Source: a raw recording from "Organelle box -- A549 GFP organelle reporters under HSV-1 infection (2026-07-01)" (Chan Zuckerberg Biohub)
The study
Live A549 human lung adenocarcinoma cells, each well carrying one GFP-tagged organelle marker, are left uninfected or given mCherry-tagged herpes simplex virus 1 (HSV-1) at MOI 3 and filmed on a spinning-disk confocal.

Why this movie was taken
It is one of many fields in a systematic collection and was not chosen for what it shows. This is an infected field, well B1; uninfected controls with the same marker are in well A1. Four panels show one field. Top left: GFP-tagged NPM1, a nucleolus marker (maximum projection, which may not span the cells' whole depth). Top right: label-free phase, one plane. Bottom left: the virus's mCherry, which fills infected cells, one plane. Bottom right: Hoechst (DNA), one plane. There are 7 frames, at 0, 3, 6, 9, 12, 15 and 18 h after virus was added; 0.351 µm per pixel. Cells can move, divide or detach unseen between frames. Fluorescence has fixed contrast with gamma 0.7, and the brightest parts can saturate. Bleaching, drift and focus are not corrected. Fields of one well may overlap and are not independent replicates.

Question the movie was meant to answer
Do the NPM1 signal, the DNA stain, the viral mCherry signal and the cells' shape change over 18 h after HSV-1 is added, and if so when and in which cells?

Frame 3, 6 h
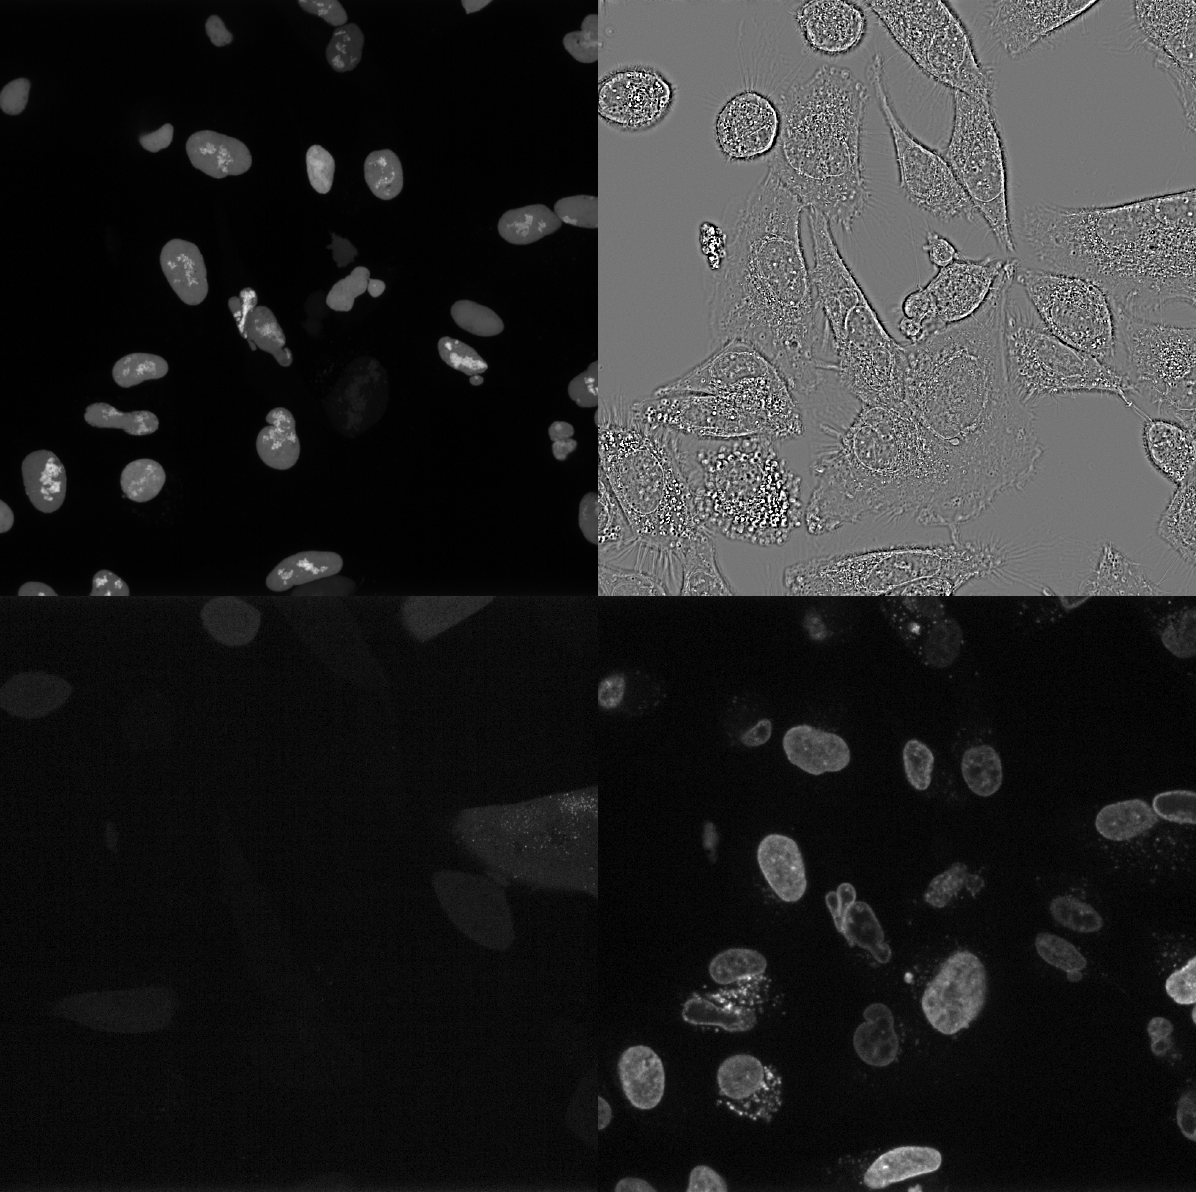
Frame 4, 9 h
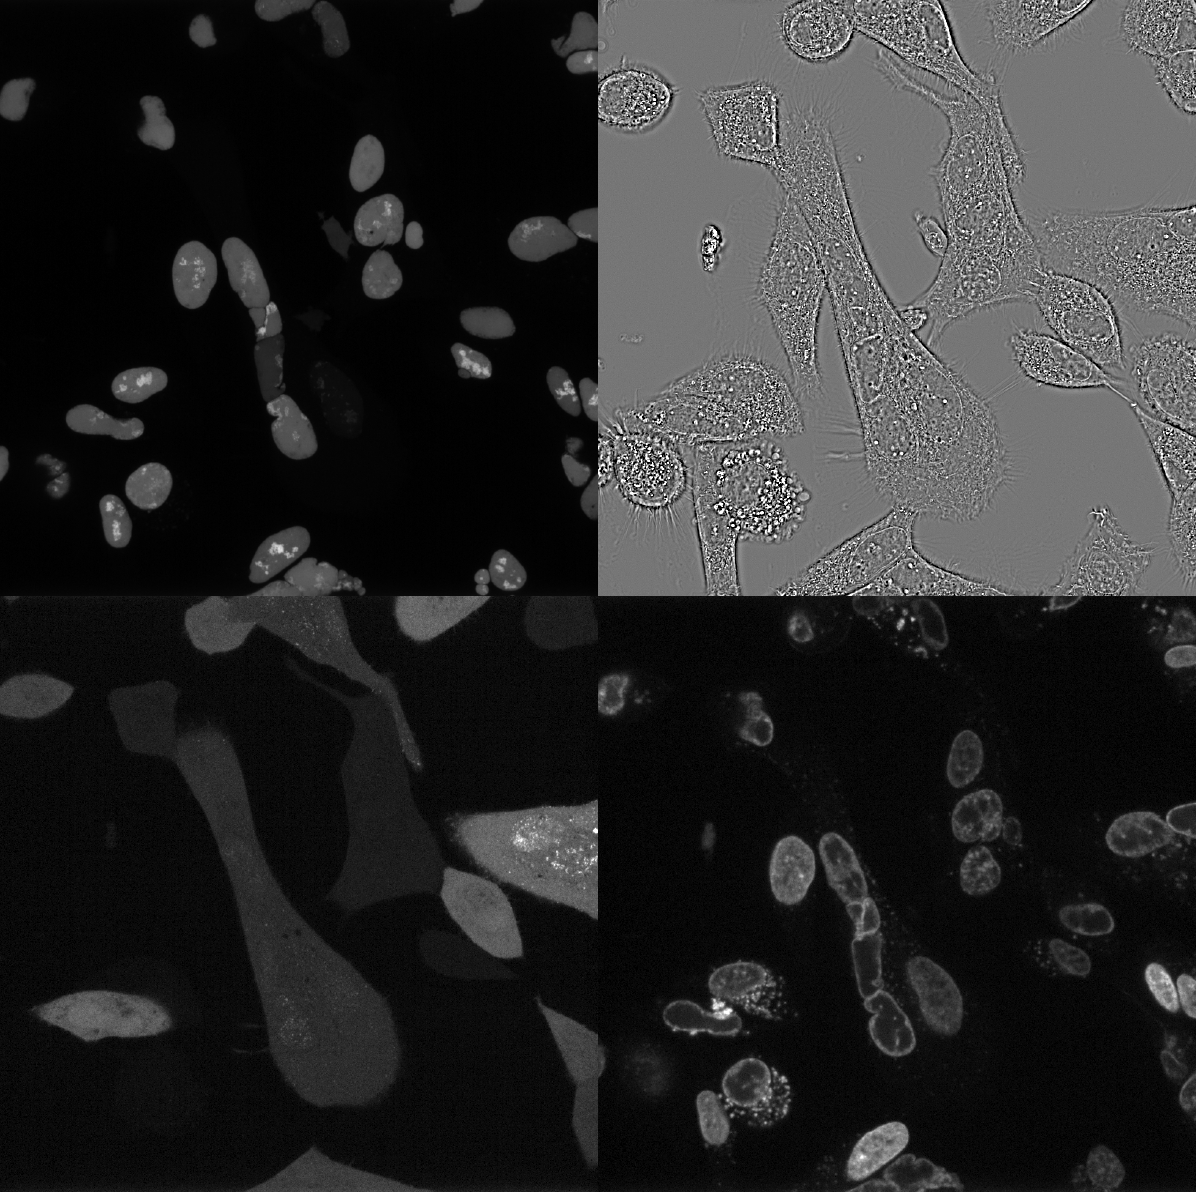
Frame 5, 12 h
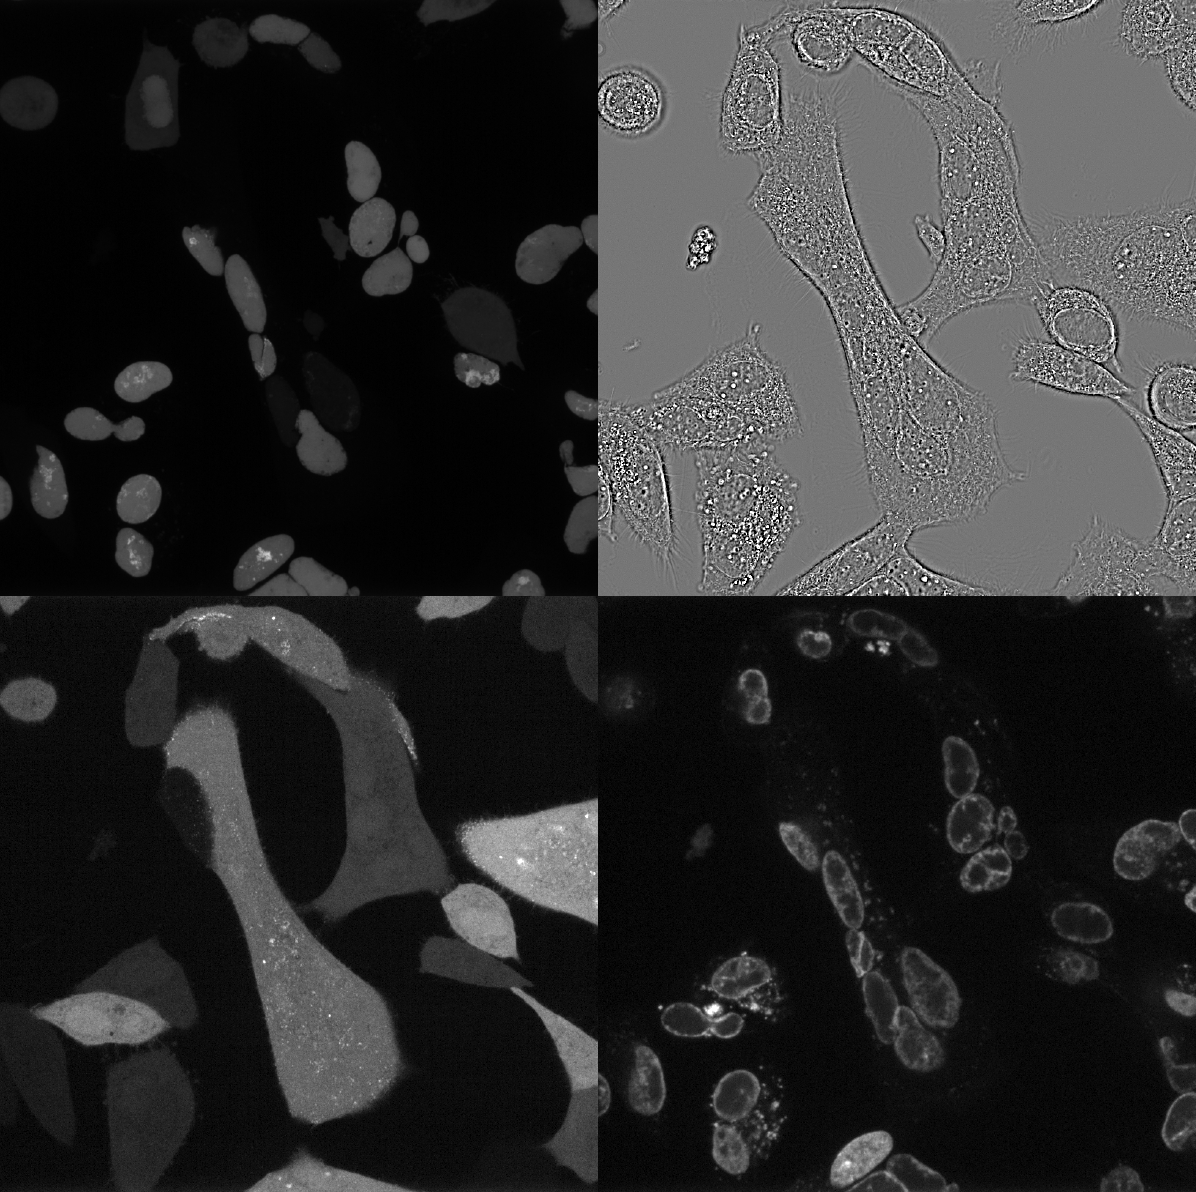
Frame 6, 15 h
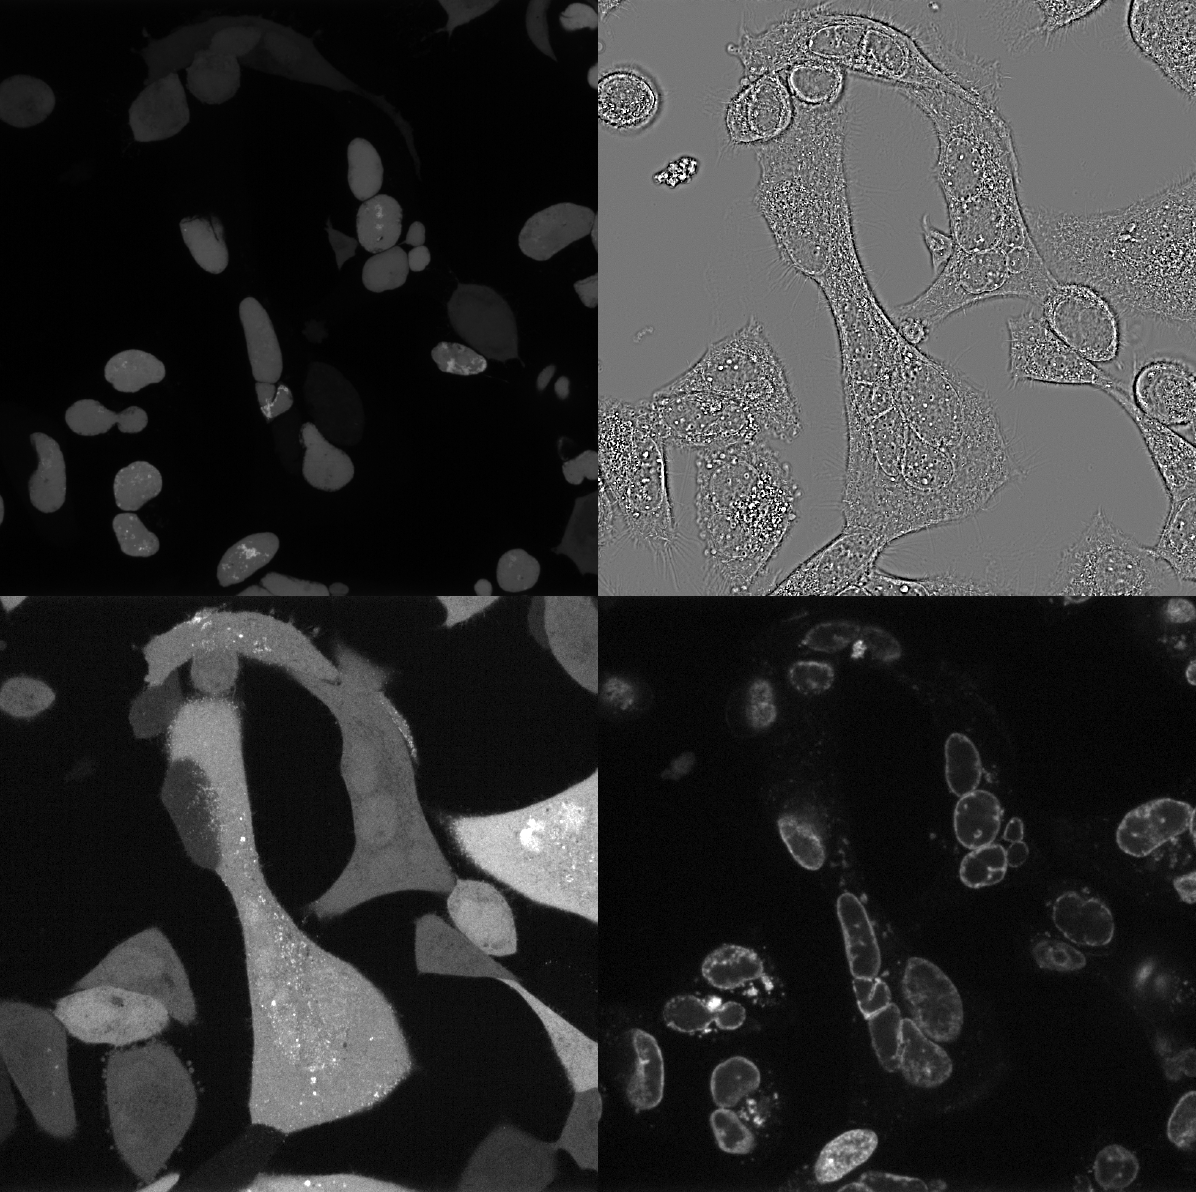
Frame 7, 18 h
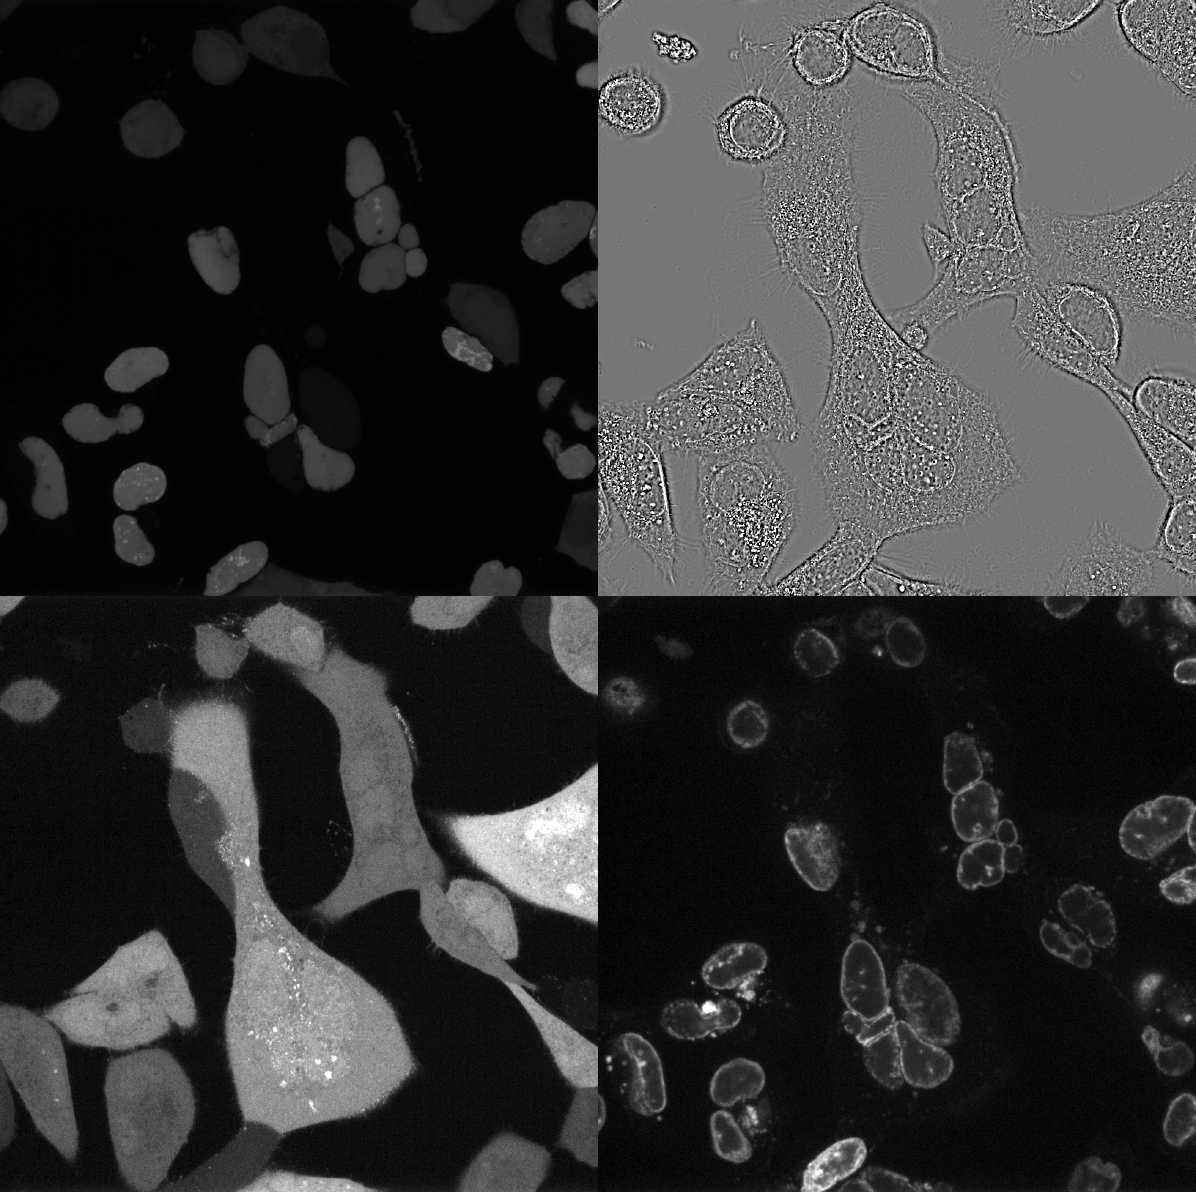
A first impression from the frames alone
Loss of NPM1 nuclear confinement is stepwise and does not rank with mCherry. Frames: GFP fills the bodies of several cells between 9 and 12 h and more by 15-18 h, while Hoechst still outlines a nucleus. The strongest mCherry cell keeps GFP mainly nuclear to 18 h. The arched cell loses confinement while still spread, so rounding is not a prerequisite. Inference: a late switch in envelope permeability or transport, or a cell-stress pathway, may operate independently of the amount of viral reporter. Most transitions fit within one 3 h interval, which hints at an abrupt event.

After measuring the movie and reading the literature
Some infected nuclei lose NPM1 within three hours
Late in herpes simplex infection a minority of cells let a nucleolar protein spread from the nucleus through the whole cell, usually (17 of 22 tracked nuclei) between two frames 3 hours apart, and the amount of viral fluorescence predicts which cells only weakly; the cause was not tested.

What is missing comes first: no second nuclear reporter, lamin marker, death dye, z-resolved GFP or faster imaging was available, so leakage, altered transport and death cannot be told apart.

What is seen: NPM1-GFP becomes diffuse in many infected nuclei, and a minority of cells then show it through the whole cell body. In the main movie the left round, oval and top round cells go from a cytoplasm/nucleus ratio of 0.02 at 9 h to 0.91-1.05 at 12 h; the arched cell follows, while still spread, by 15 h. The top-left cell was caught part-way at 0.39. Most cropped releasers keep a Hoechst outline, but the left round cell has no clear rim.

The same change is in all three other infected fields opened, from the same well. In two uninfected fields, five of six cropped cells with cytoplasmic GFP were dividing or just divided; one abnormal cell kept it for 9 h. Not every flagged control nucleus was cropped.

Stepwise: 17 of 22 tracked nuclei exceed 0.8 on the first frame after the change; five do not, and one of those may be a wrong pick. Of 98 nuclei not called released at 18 h, 81 are below 0.05, but 13 lie at 0.05-0.4 and four higher. Picking by eye favours this two-state picture, and 3 h sampling cannot show whether the event is abrupt.

Ranking: the reader's 'does not rank' is too strong. The strongest expressers may stay confined (main, B_1_13) or release (B_1_14, B_1_10), and mCherry before release spans 0.012-0.75. Yet no release occurred in 63 transitions below 0.01, and among mCherry-positive nuclei releasers average the 63rd percentile for mCherry (p=0.03) and the 61st for time since onset (p=0.02; 20 releases, uncorrected, nuclei not independent). Above mCherry 0.08 no relation was detected.

Image processing: maximum projection could mix nucleus and cytoplasm in round cells, but a cell already round held its GFP in the nucleus and flat cells release too. It does make ratios and GFP totals approximate. Bleed-through is excluded by the brightest mCherry cell.

Mechanism is inference. Pore or envelope damage fits published EM (PMC6584977). Two binucleate cells emptied both nuclei in one interval, hinting at a cell-wide trigger; one syncytial nucleus dimming alone argues the other way. NPM1 redistribution by UL24 is known (PMC3019417). I found no report of this live cytoplasmic step, but the key gating paper could not be opened. This is a real effect and probably a live view of known late nuclear damage.

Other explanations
1. Altered export, import or NPM1 retention with an intact envelope: about 0.2, not testable here. For: NPM1 shuttles (established knowledge); paired nuclei change together. Against: near-complete equalisation in 3 h, weakly.
2. Cell-death or stress pathway that destroys the barrier: about 0.2; may lie upstream of leakage. For: several releasers are round; two releases had mCherry below 0.03 beforehand (0.012 and 0.028); two have speckled Hoechst. Against: others stay spread with a smooth rim for 3-6 h. No death dye.
3. Mitosis or failed mitosis: about 0.05. Against: rimmed rather than condensed Hoechst in most releasers. For: one uninfected cell that entered mitosis kept cytoplasmic GFP for 9 h, so persistence alone does not exclude it.
4. Projection blur from round cells: about 0.02 for the effect as a whole. The left cell was already round at 6-9 h with confined GFP, and flat cells show it too. Projection does distort exact ratios.
5. mCherry bleed-through or display gain: <0.01; the brightest mCherry cytoplasm has near-background GFP.
6. Set tightly by viral load or time: not supported; by frames since onset 1/56, 8/109, 11/78, 3/34, 0/3. A weak positive relation is present.

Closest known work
Nearest, PMC6584977 (opened, passages): EM of HSV-1-infected Vero cells, dilated nuclear pores and a possible membrane break at 12-16 h, helped by viral Us3; cites earlier reports of nuclear envelope breakdown in herpesvirus infection. Same: late damage to the nuclear barrier. Left as new: a live host nuclear protein spreading in single cells, its timing to 3 h, and its weak relation to viral reporter.
PMC3019417 (opened in full): abstract that UL24 is involved in B23/NPM1 redistribution; 'throughout the nucleus' is stated for nucleolin. Same protein and virus; no cytoplasmic step.
PMC10535440 (opened, passages): cites B23 dispersal by UL24; no cytoplasmic NPM1 in passages read.
PMC5676043 (opened, passages): live imaging of 400 YFP-tagged host proteins in HSV-1 infection over 12 h; reports SLTM and YTHDC1 redistribution within nuclei; no NPM1 leak in passages read.
PMC8310316 (opened, passages): live dyes for plasma-membrane permeability in HSV plaques; a different barrier.
PMC2519620 (Hofemeister and O'Hare 2008, pore gating in infected cells): tried, not open; likely the most direct prior test, result unchecked.
PMC13228041 (search result only): GRWD1, lamin A/C degradation and HSV-1 egress.

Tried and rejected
Automatic release calls were not trusted, because rings touching bright neighbours or leaving a round cell give false values. Releases were therefore picked by eye for a filled cell, which partly builds in the two-state pattern; picks were not blinded. Four of 28 picks could not be tracked and two tracked ones were dropped as ambiguous. Bleed-through and projection blur were tested and rejected for the effect as a whole. 'No relation to mCherry' was tested and not upheld. The GFP budget in boxes is rough: projection and neighbours enter, and the oval-cell box rises again at 18 h. Onset time is limited by 3 h sampling and by shortened tracks. mCherry is one plane and varies with cell height.

